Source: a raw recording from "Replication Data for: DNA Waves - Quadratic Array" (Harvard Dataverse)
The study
Cell-free polymer biophysics. Solutions of purified, stained DNA are driven by pressure through a square array of fixed micropillars and filmed. DNA length (1 to about 166 kbp), concentration, buffer and pressure vary between recordings, so that behaviour can be compared across conditions. Nothing is alive or enzymatically active.

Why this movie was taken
It is one condition of that collection: phage lambda DNA (48.5 kbp), 50 ng/uL in 0.2x TE, nominally 1500 mbar, mid-array (inferred from the file name). Others in the series use 2000 and 3000 mbar. Single-panel widefield fluorescence, 10x. Grey is DNA-bound dye (YOYO-1 per the paper); brightness roughly follows local DNA amount and illumination. Pillars (pitch about 18 µm) and walls are dark. Single molecules are not resolved. About 1.60 µm/pixel (inferred). 225 consecutive raw frames, 21.0 ms apart, 19 ms exposure, 17.70 to 22.42 s into a 40 s recording. When pressure was switched on or off, and the flow direction, are unknown. Fluid can pass several pillars between frames, so apparent motion can mislead. One fixed contrast, gamma 0.8; brightness is not comparable between movies. The excerpt was not chosen for its content and may be uneventful.

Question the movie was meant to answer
How is DNA fluorescence distributed across the pillar array under this driving pressure, and does the distribution change over time?

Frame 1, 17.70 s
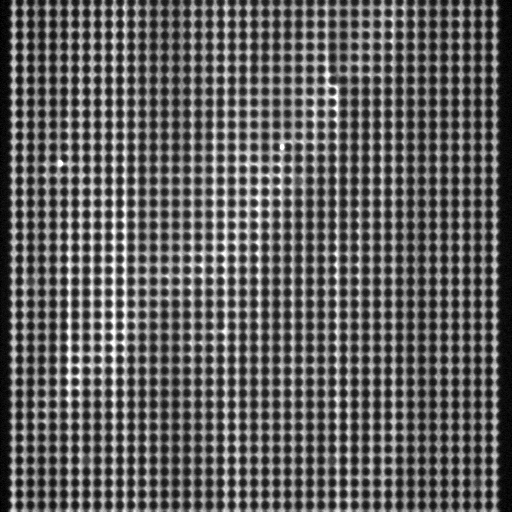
The system is a crowded solution of lambda DNA pushed through a lattice of fixed posts. Each 48.5 kbp molecule is a flexible coil roughly a micrometre across at rest, but its contour is about 16 µm, close to the pillar pitch. At 50 ng/µL in low salt, neighbouring coils probably touch or overlap. Flow through the gaps stretches them and they recoil entropically, so the liquid should be viscoelastic. In other polymer solutions, fast flow past posts stores elastic stress that can destabilise the flow even without inertia. The experiment asks whether DNA stays evenly spread at this pressure or reorganises.

DNA is already unevenly distributed. It fills the whole array, but is enriched in long, narrow lanes between pillar columns, parallel to the side walls, suggesting that the flow runs along this axis. Brighter segments also form a broken oblique band crossing many columns, where DNA brightens some cross-gaps between pillars as well. Near one end of the band, a sharp, stepped boundary separates DNA-rich from DNA-poor gaps. Illumination would not vary so abruptly. Diffusion across one pitch would take minutes, so such contrasts could outlast their cause. The few compact bright spots may be aggregates or trapped DNA. One frame cannot show whether the band travels or is stationary.

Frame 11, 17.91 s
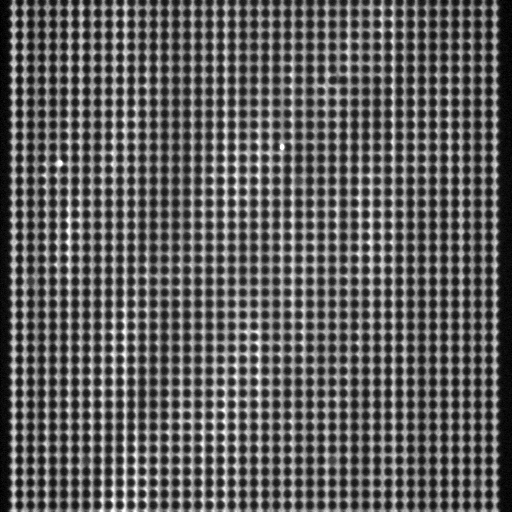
The DNA-rich band travels as a coherent wave along the pillar columns. Its brightest segment, near one side wall, advances toward the end of the array where the step lay, at roughly 1 to 1.5 mm/s, and has largely dispersed by 17.91 s. Meanwhile a second oblique band enters from the opposite end and moves the same way, so the enrichment recurs.

Diffusion is far too slow for this, so flow must be redistributing DNA. Probably stretched, overlapping coils store elastic stress, and concentration and flow resistance reinforce each other, as proposed for other polymer solutions. Pattern speed need not equal fluid speed, and aliasing remains possible.

The compact spots stay put, consistent with DNA or debris stuck to posts. A small dark site beside the former step also persists while the step fades, suggesting a local defect or blockage that deflected DNA there. My earlier suggestion that contrasts could outlast their cause does not hold under this flow, which erased the step within about 0.2 s.

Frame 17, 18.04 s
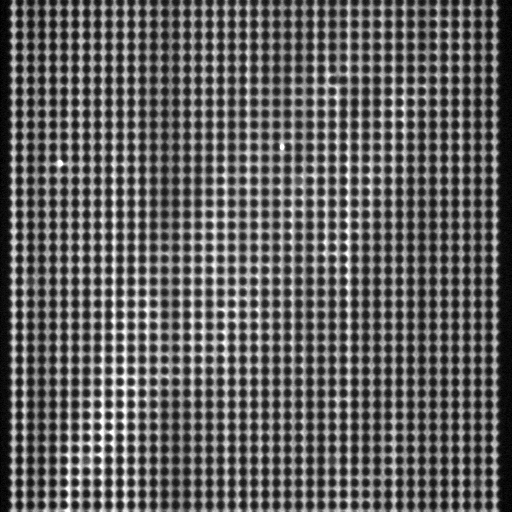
The second DNA-rich wave is now inside the array and has organised into an almost continuous oblique band, running from near one side wall toward the opposite side and far end. Its segments keep advancing along the pillar columns at about 1.4 mm/s, roughly as fast as the first wave, which supports recurring travelling enrichment rather than a one-off plug. The steady frame-to-frame progress makes aliasing less likely, though not excluded.

DNA is most concentrated in the segment nearest the wall, where cross-gaps brighten along with the lanes. There, coils probably fill the slow regions between successive posts instead of staying in fast streams. A DNA-poor strip lies beside the band, as expected if flow gathers DNA locally at its neighbours' expense. The segment looks stronger than before, but whether it grew here or arrived that way is unclear.

DNA again outlines the fixed dark site, supporting a local defect that deflects passing material.

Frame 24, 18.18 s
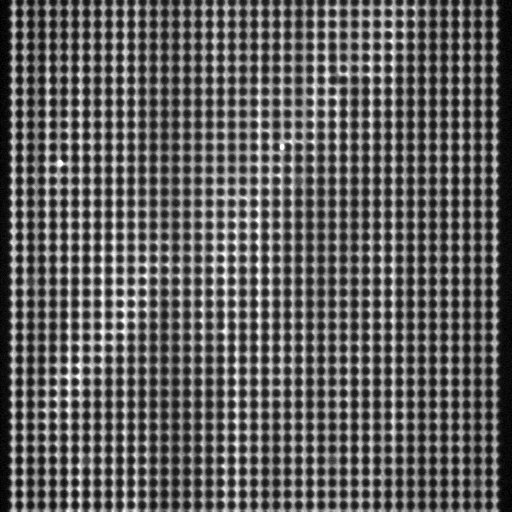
The second DNA-rich wave keeps advancing along the pillar columns, at roughly 1 mm/s (earlier estimate 1.4), and its leading part has reached the far end of the array. The band has become narrower in mid-array, where DNA was spread over a wide patch, while its near-wall segment has dimmed. DNA is therefore being rearranged within the wave as well as carried along. Probably crowded, overlapping coils raise the local viscosity and shift streamlines sideways, a feedback proposed for DNA waves in pillar arrays (PMC10603618); out-of-step transport in adjacent columns could look similar.

DNA in the wave brightens the cross-gaps between successive posts much more strongly than the lanes, whereas behind it DNA lies mainly in long lanes. In similar square arrays these gaps are DNA-poor zones whose vortices accumulate and shed DNA (PMC10893274), so the wave may be filling them, without DNA necessarily changing columns.

As the wave passes the fixed dark site, a sharp step re-forms beside it, resembling the first one. This supports a step produced by passing DNA meeting a local defect. No distinct third band is yet visible at the entry end.

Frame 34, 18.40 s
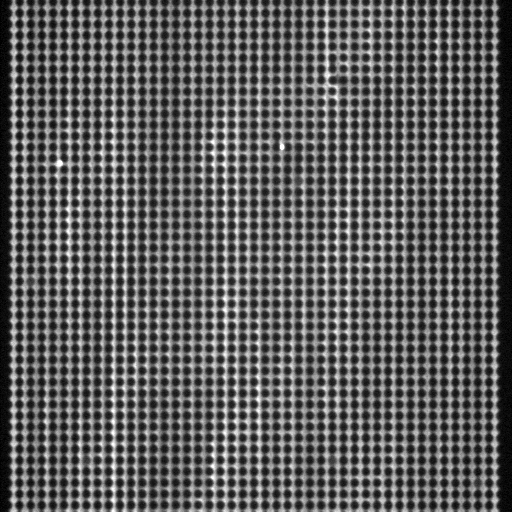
The second DNA-rich wave breaks up while still travelling. Its near-wall segment advances at about 1.2 mm/s, shrinks and loses brightness, and by 18.40 s little distinguishes it from nearby lanes. Cross-gaps that glowed within this segment dim, leaving DNA mainly in lanes. Probably the coils filling spaces between successive posts are swept back into the streams, as vortices in similar arrays accumulate and shed DNA (PMC10893274), though in-plane flow cannot be tracked here.

Mid-array, DNA gathers into a bundle of bright lanes that peaks near 18.25 s and fades within tens of milliseconds. A DNA-poor strip separates it from the near-wall segment, consistent with local focusing, although simple passage of richer solution is possible.

From about 18.33 s, DNA-rich lanes beyond the midline advance the same way, while others lengthen at the entry end. These may be a third, more diffuse wave, so recurrence seems irregular rather than clocklike.

DNA outlines the fixed dark site more sharply, and the step beside it survives as the main wave fades, so sustained local deflection, not just the wave front, probably maintains it.

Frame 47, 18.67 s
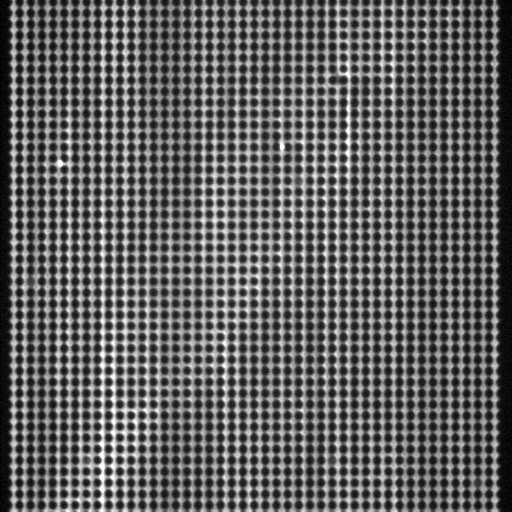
The solution assembles another oblique DNA-rich band, so what I called a diffuse third wave has become a well-organised one. Mid-array, lanes bright at 18.48 s advance along the columns at about 1 mm/s, then broaden by 18.63 s into a patch where DNA also fills cross-gaps. A dense near-wall segment follows, appearing at the entry end from about 18.54 s and lying well inside the array only by 18.67 s. It seems to linger there because more of the sloping band is still arriving, so its own speed cannot yet be read.

By 18.67 s the two join in an oblique band whose trailing edge falls in steps, about 1.3 posts per column. The near-wall part comes last because the band slopes, so crowded coils need not be slowing it, and the pattern could move differently from the fluid. Similar obliqueness in successive bands suggests a preferred organisation; their timing is still too sparse to call periodic.

At the dark site, the DNA-rich lane shifts to the opposite side from about 18.59 s. The obstacle seems fixed, and a sloping front reaching one side first could explain the change, although local rerouting remains possible.

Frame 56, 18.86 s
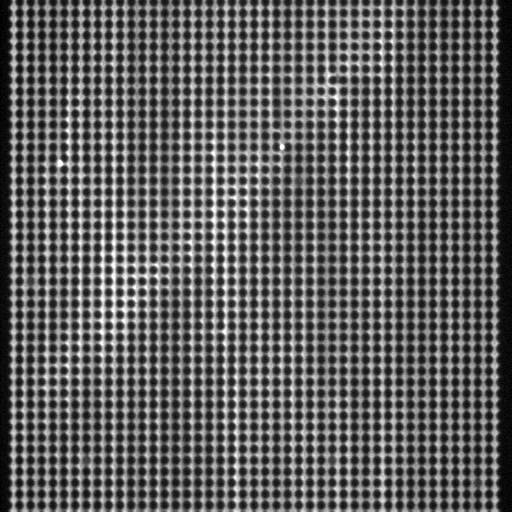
The third DNA-rich wave flattens into a nearly continuous diagonal band as its parts advance unequally. The dense near-wall segment moves at roughly 1.3 mm/s and the mid-array part at about 1.0 mm/s, so the trailing near-wall end catches up and the band falls from about 1.3 to nearly one post per column between 18.67 and 18.84 s. Crowded coils therefore do not hold the near-wall part back. Speed probably depends on how flow is shared between columns at each moment.

By 18.84 s the band lies close to the lattice diagonal. DNA fills cross-gaps along its stepped edge, so the square array may guide sideways transfer between neighbouring columns, although filling of slow zones between successive posts would look the same. A DNA-poor region follows the mid-array part, as in the earlier waves, while the pale strip ahead of the near-wall segment fills in.

At the dark site, the DNA-rich lane on the entry side gives way to a short staircase one column over, again suggesting rerouting as the band passes. New mid-array lanes reach the entry end by 18.86 s, but whether they seed another wave is unclear.

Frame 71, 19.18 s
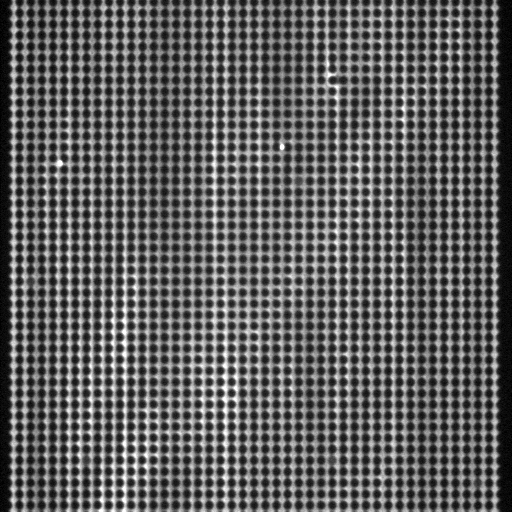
The third DNA-rich wave dissolves and a fourth replaces it with nearly the same obliquity. The old near-wall segment travels at roughly 1.1 mm/s, loses its bright cross-gaps and by about 19.03 s survives mainly as long lanes, much as the second wave ended and at about the same distance into the array. A DNA-poor strip then widens beside them.

By 19.07 s, two separate DNA-rich patches appear, one mid-array near the entry end and another past the midline. The latter advances at roughly 1 mm/s, while the mid-array patch seems to slow after 19.13 s. With dense near-wall lanes filling the entry end by 19.18 s, they form a steep diagonal spanning most of the columns. The wave becomes visible first on its leading, opposite-wall side and last near the wall, as expected for a sloping band entering the array.

The mid-array lanes seen at 18.86 s faded before this, so they probably did not seed it directly. Near-wall DNA arrived most strongly at about 17.97 and 18.63 s and is arriving again now, so the first three arrivals are roughly 0.6 s apart, too few to call periodic.

DNA dims around the fixed dark site, then outlines it sharply again as the new wave arrives.

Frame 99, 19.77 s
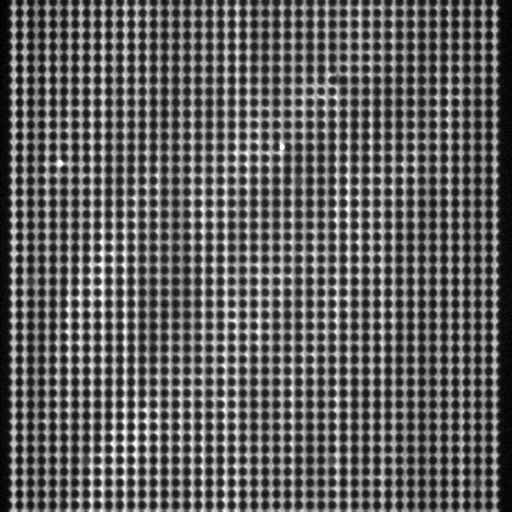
Waves of DNA enrichment now follow one another quickly. The fourth draws its near-wall and mid-array patches into an almost continuous diagonal by 19.36 s, linking the entry-end half of the array to the dark site, and then breaks up. A fifth enters near the wall as that diagonal completes and forms a similar, more broken band by 19.66 s. Its near-wall segment keeps a fairly steady pace of about 1.1 mm/s and dims as it spreads along lanes, so it weakens without stalling. By 19.77 s another dense segment occupies the entry end.

Near-wall arrivals at about 19.22, 19.41 and 19.74 s are only 0.2 to 0.3 s apart, so the roughly 0.6 s spacing of the first waves does not hold. The obliquity recurs but the timing does not, suggesting that the lattice and flow favour an orientation while elastic instability, if that is the driver, triggers waves irregularly.

A DNA-poor strip again separates the near-wall and mid-array parts. The fading band leaves DNA in stepped cross-gaps leading to the dark site, consistent with sideways transfer there, although its direction cannot be seen.

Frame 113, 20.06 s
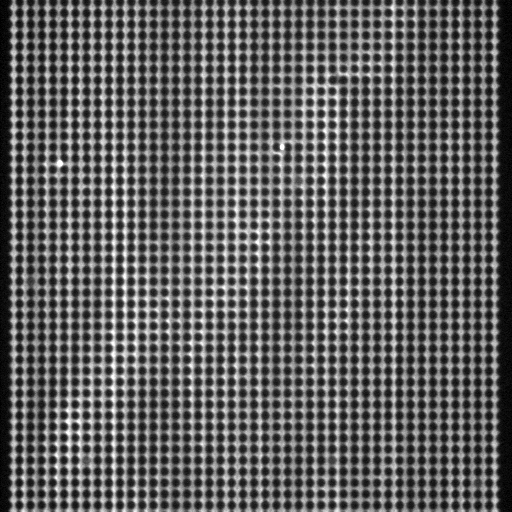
The DNA supply becomes more frequent. A new dense near-wall segment enters from about 19.83 s and is strongest at the entry end near 19.91 s, while the previous one, which arrived around 19.74 s, is still in the array. They advance at roughly 1.2 to 1.4 mm/s. Successive waves therefore overlap in the field, yet can still be told apart near the wall as parallel bands.

By 20.02 s the newer pulse joins mid-array DNA in one diagonal from the entry end near the wall to the dark site. DNA replaces the poor strip that separated the two parts at 19.77 s, filling cross-gaps there. By 20.06 s the diagonal extends beyond the dark site through lit cross-gaps, reaching a bright lane about five columns over that runs to the far end.

DNA around the dark site fades at 19.87 s and returns by 19.91 s, before the diagonal is complete. The defect may help guide the pathway, but similar obliqueness far from it suggests that polymer stress and lattice geometry also matter.

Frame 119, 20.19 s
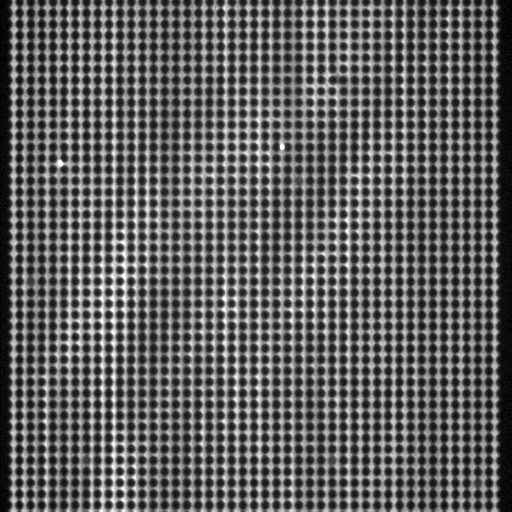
The solution now carries two roughly parallel oblique DNA-rich bands, an older wave and the next one behind it. The diagonal completed at 20.06 s keeps moving, its near-wall and mid-array parts both at roughly 1.0 to 1.5 mm/s. Its mid-array part approaches the dark site and loses its bright lanes and cross-gaps by 20.19 s, while its near-wall part remains dense. The diagonal thus breaks because one part disperses, not because the other stalls.

Meanwhile DNA brightens past the midline from about 20.10 s and loosely lines up with DNA entering near the wall into a second stepped band on the opposite-wall side of the first. A DNA-poor strip separates the bands, consistent with flow gathering DNA into each from between them, or with rich and poor solution arriving in turn. This second band still lies a few hundred micrometres short of the dark site, which weakens the idea that the defect sets the obliqueness; polymer stress and lattice geometry probably do.

DNA fades from the cross-gaps leading beyond the site, so that extension was brief. The second band's dense near-wall segment has reached the entry end by 20.19 s.

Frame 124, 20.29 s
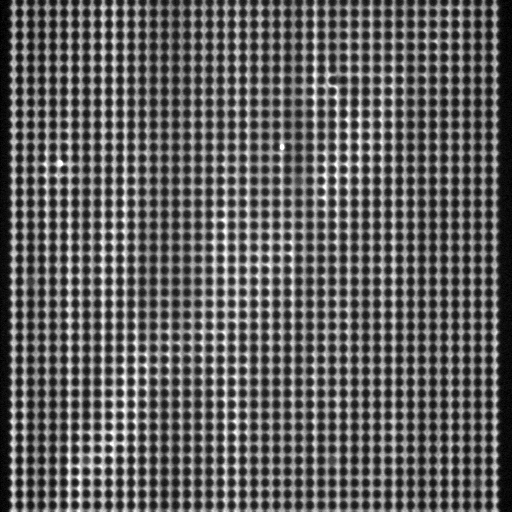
The next wave gathers its DNA-rich groups into one oblique band. The newly arrived near-wall segment becomes a dense staircase at the entry end, while a mid-array patch advances at roughly 1.3 mm/s. The group past the midline, which formed the second band at 20.19 s, is this wave's leading part and moves steadily along the columns at about 1 mm/s. By 20.29 s DNA fills cross-gaps between the groups, and a nearly continuous, stepped diagonal runs on toward the dark site. Neighbouring column groups probably come briefly into step, with concentrated, stressed coils favouring sideways transfer, though in-plane flow cannot be followed directly.

The older near-wall segment loses its bright cross-gaps and stretches into long lanes. A DNA-poor strip widens between these lanes and the new diagonal.

As the leading part draws near, DNA lines up with the dark site, curling around it in an S-shaped path. The site dims before this path appears, again indicating intermittent rerouting that follows the arrival of waves. The band reached this obliquity before meeting the site, so the defect probably redirects DNA locally without setting the tilt.

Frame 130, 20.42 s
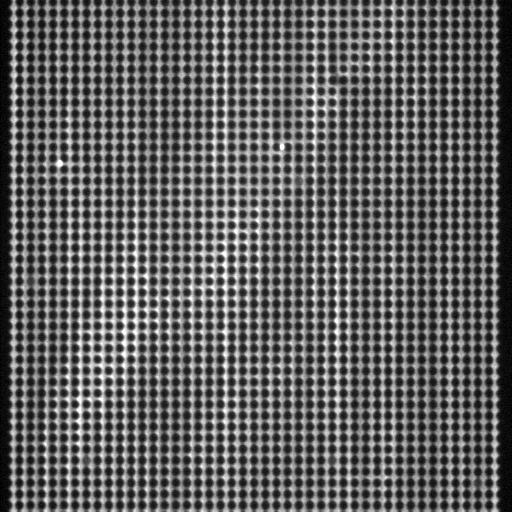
The solution holds one oblique band together while its DNA-rich parts move on at somewhat different rates. By about 20.36 s DNA links the near-wall segment, the mid-array patch and the dark site, and by 20.38 s the diagonal continues past the site toward the far end, dropping a little over one post per column.

The near-wall segment advances at about 1.1 mm/s overall, filling much of the DNA-poor strip ahead of it. The mid-array patch moves on by roughly 100 µm by 20.38 s and then pauses briefly. By 20.42 s DNA also appears ahead of it as paired long lanes, probably shed into faster streams. The oblique pattern therefore travels mostly as a whole, but is reshaped by uneven transport and perhaps sideways transfer, not carried as a rigid plug.

At the dark site the S-shaped route lasts only about one frame. DNA then outlines a cross-gap beside it, and later forms stepped paths on both sides. Beyond the site the extension is thinning by 20.42 s, and no new dense near-wall segment has followed at the entry end.

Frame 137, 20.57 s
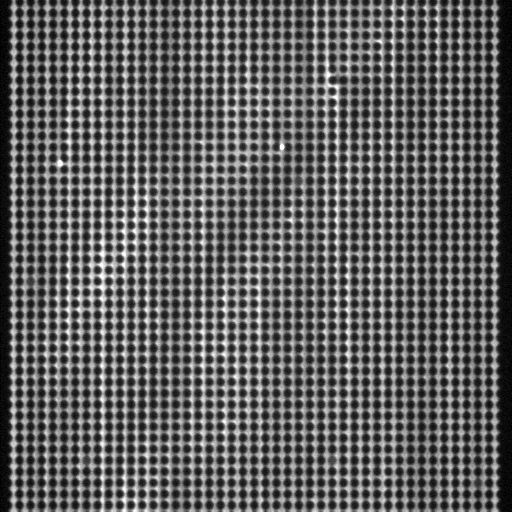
The solution completes its oblique pathway, then loses the middle of it as a parallel one starts. DNA links the near-wall segment, mid-array patch and dark site around 20.46 to 20.48 s. The mid-array patch then moves on at roughly 1.2 mm/s and by 20.57 s is diffuse, with few bright cross-gaps, while the near-wall part follows at nearly the same pace, about 1.1 mm/s. The diagonal therefore breaks mainly because its mid-array DNA disperses, in about the same part of the array as in the previous wave, not because its parts outrun one another.

A DNA-poor region opens behind the departing patch. From about 20.52 s, DNA on its entry-end, opposite-wall side collects in a second, stepped band with similar obliquity. Flow is probably gathering DNA from between the bands, although successive rich and poor pulses could look alike. Another dense group of lanes reaches the entry end by 20.57 s.

At the dark site, DNA follows a hooked route shifting it one column, visible from about 20.44 s to 20.57 s. This detour can thus outlast the single frame noted earlier, and persists while the diagonal breaks, supporting deflection by the defect itself.

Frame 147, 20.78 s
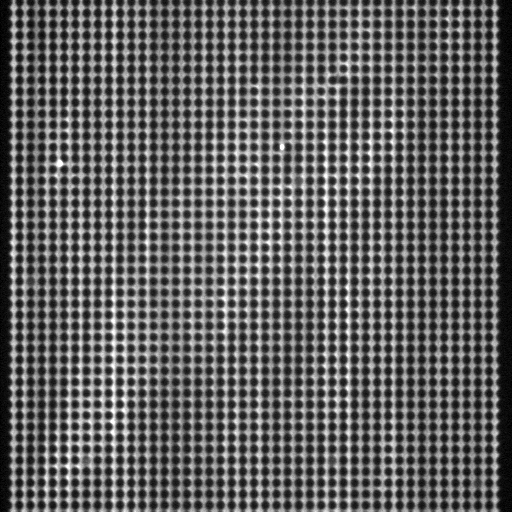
The solution builds its next oblique pathway from parts already present: the stepped mid-array band and the dense near-wall segment entering behind it. By 20.63 to 20.67 s DNA fills cross-gaps between them, and a nearly continuous diagonal leads toward the dark site. The parallel band I described at 20.57 s was thus the leading part of this diagonal, not a separate structure.

The older near-wall segment moves on and loses its bright cross-gaps, leaving long lanes by about 20.67 s. Both parts of the new diagonal advance at roughly 1 to 1.2 mm/s. This similar pace probably keeps them in step, so the band stays linked, though broader and dimmer, at 20.78 s. A DNA-poor region follows its mid-array edge, and no new dense near-wall segment has yet followed.

Past the midline, DNA-rich lanes and short steps form a looser, roughly parallel group. At the dark site, the hook gives way to changing stepped routes on both sides, so deflection there remains intermittent.

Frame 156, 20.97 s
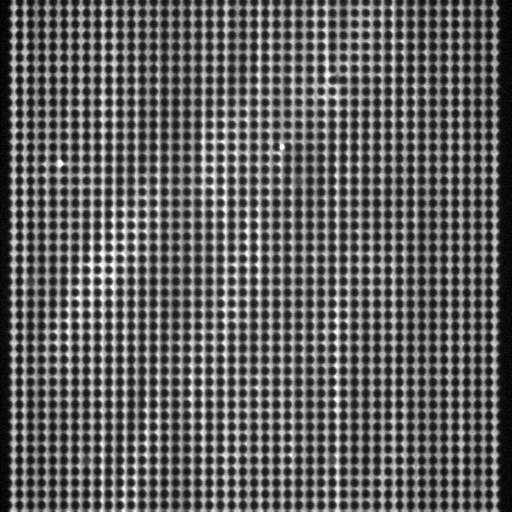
The solution keeps the near-wall part of its diagonal dense while the link to mid-array thins. DNA runs from this segment through mid-array toward the dark site until about 20.86 s. The near-wall segment advances steadily at about 1.2 mm/s and becomes a compact, bright staircase with DNA-filled cross-gaps. Its peak enrichment stays roughly 10 to 14% above the usual local level, so it holds DNA in the slow spaces between successive posts without clearly gathering more. A DNA-poor strip now separates it from mid-array DNA. Because the near-wall pace hardly changes, the split probably comes from dispersal of the mid-array part, not from a stall near the wall.

Mid-array DNA connects to the dark site again around 20.95 s, then that link thins. Behind it, stepped segments and new entry-end lanes line up into a second, looser oblique band by 20.97 s.

Past the midline, the loose group gives way to a long lane in the dark site's own column. Beside the site DNA hooks around and continues one column over, supporting local deflection by the defect.

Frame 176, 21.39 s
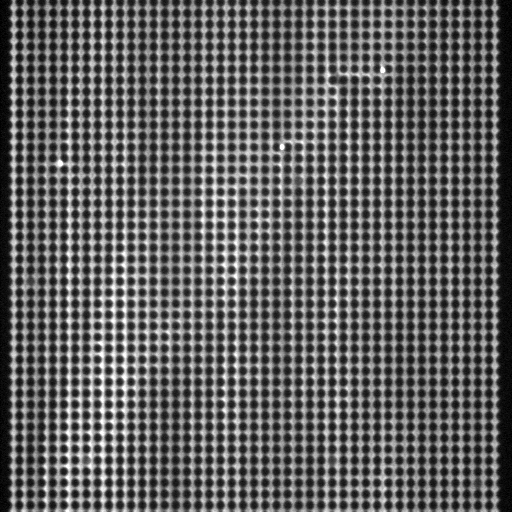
The solution rebuilds its oblique pathway and a new compact DNA-bright object lodges in the array. The near-wall staircase moves on and disperses by 21.11 s. A mid-array patch, advancing at very roughly 1 mm/s, then joins DNA-rich lanes past the midline in a broad diagonal by 21.18 s. A dense near-wall segment enters by 21.24 s and becomes the brightest part by 21.39 s.

The object appears abruptly at 21.20 s, within a single frame, about four columns beyond the dark site, as the leading part of this wave reaches that row, and stays put. Probably the wave delivered an aggregate or stained debris that caught between posts, supporting my reading of the other fixed spots.

From about 21.30 s DNA fills successive cross-gaps along one row between the object and the dark site, still visible at 21.39 s. Earlier waves lit this row only briefly. The new obstacle probably extends the local detour sideways, although which way DNA crosses is unresolved. The blocked gap of the dark site stays as dark as before, so it has neither filled nor cleared.

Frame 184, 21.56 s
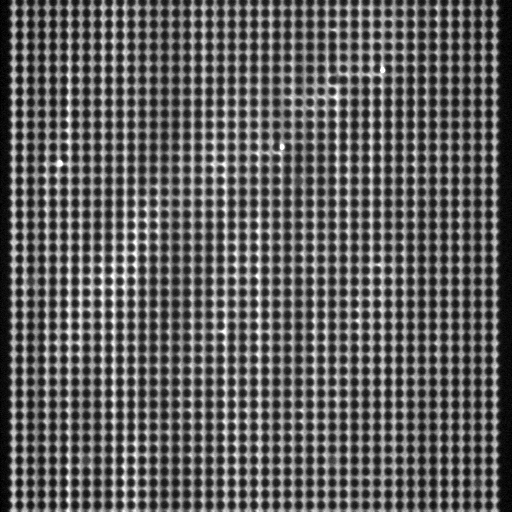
The solution completes its oblique pathway, then lets the middle fade. The near-wall segment advances at roughly 1.2 to 1.3 mm/s and shrinks into a shorter, dimmer staircase. By 21.49 to 21.54 s DNA-filled cross-gaps link it through mid-array to the dark site. By 21.56 s the mid-array part has thinned and long lanes trail behind, with no dense near-wall successor yet at the entry end. The near-wall end moves faster than mid-array, at about 1 mm/s, so the band flattens to about one post per column, as the third wave did.

Fixed objects steer DNA locally. The cross-row between the dark site and the newly lodged object persists, so this detour outlasts the changes in the wave. At the fixed mid-array spot, DNA-filled cross-gaps switch around 21.47 s from the opposite-wall to the near-wall side. A sloping band sweeping along the columns brightens those two sides in this order anywhere in the array, so no rerouting at the spot is needed. A looser stepped group past the midline also suggests that lattice and polymer stress, not the fixed spots, set the obliquity.

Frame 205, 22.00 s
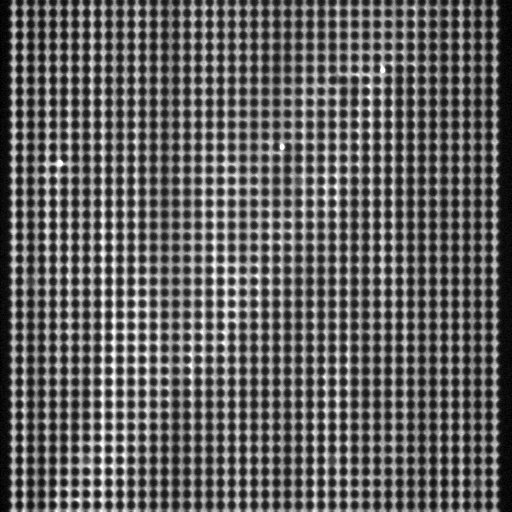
The solution rebuilds its oblique pathway, again spanning most of the array. The old near-wall staircase leaves by 21.70 s as a successor fills the entry end. This one advances at very roughly 1 mm/s and by 21.91 s loosens into lanes. A broad mid-array band, forming by 21.79 s, tightens into a compact patch with glowing cross-gaps at 21.91 s, as another dense near-wall segment enters. By 22.00 s DNA fills part of the poor strip between them. Arrival and sideways transfer probably both contribute; the frames cannot separate them.

The DNA-rich group past the midline becomes the diagonal's leading part. Its stepped edge now approaches the lodged object, but earlier waves, before the object arrived, also reached beyond the dark site toward the opposite wall. Neither obstacle therefore fixes where the pathway ends. The cross-row between these two sites persists throughout, supporting a lasting local detour, while the hook beside the dark site brightens only intermittently.

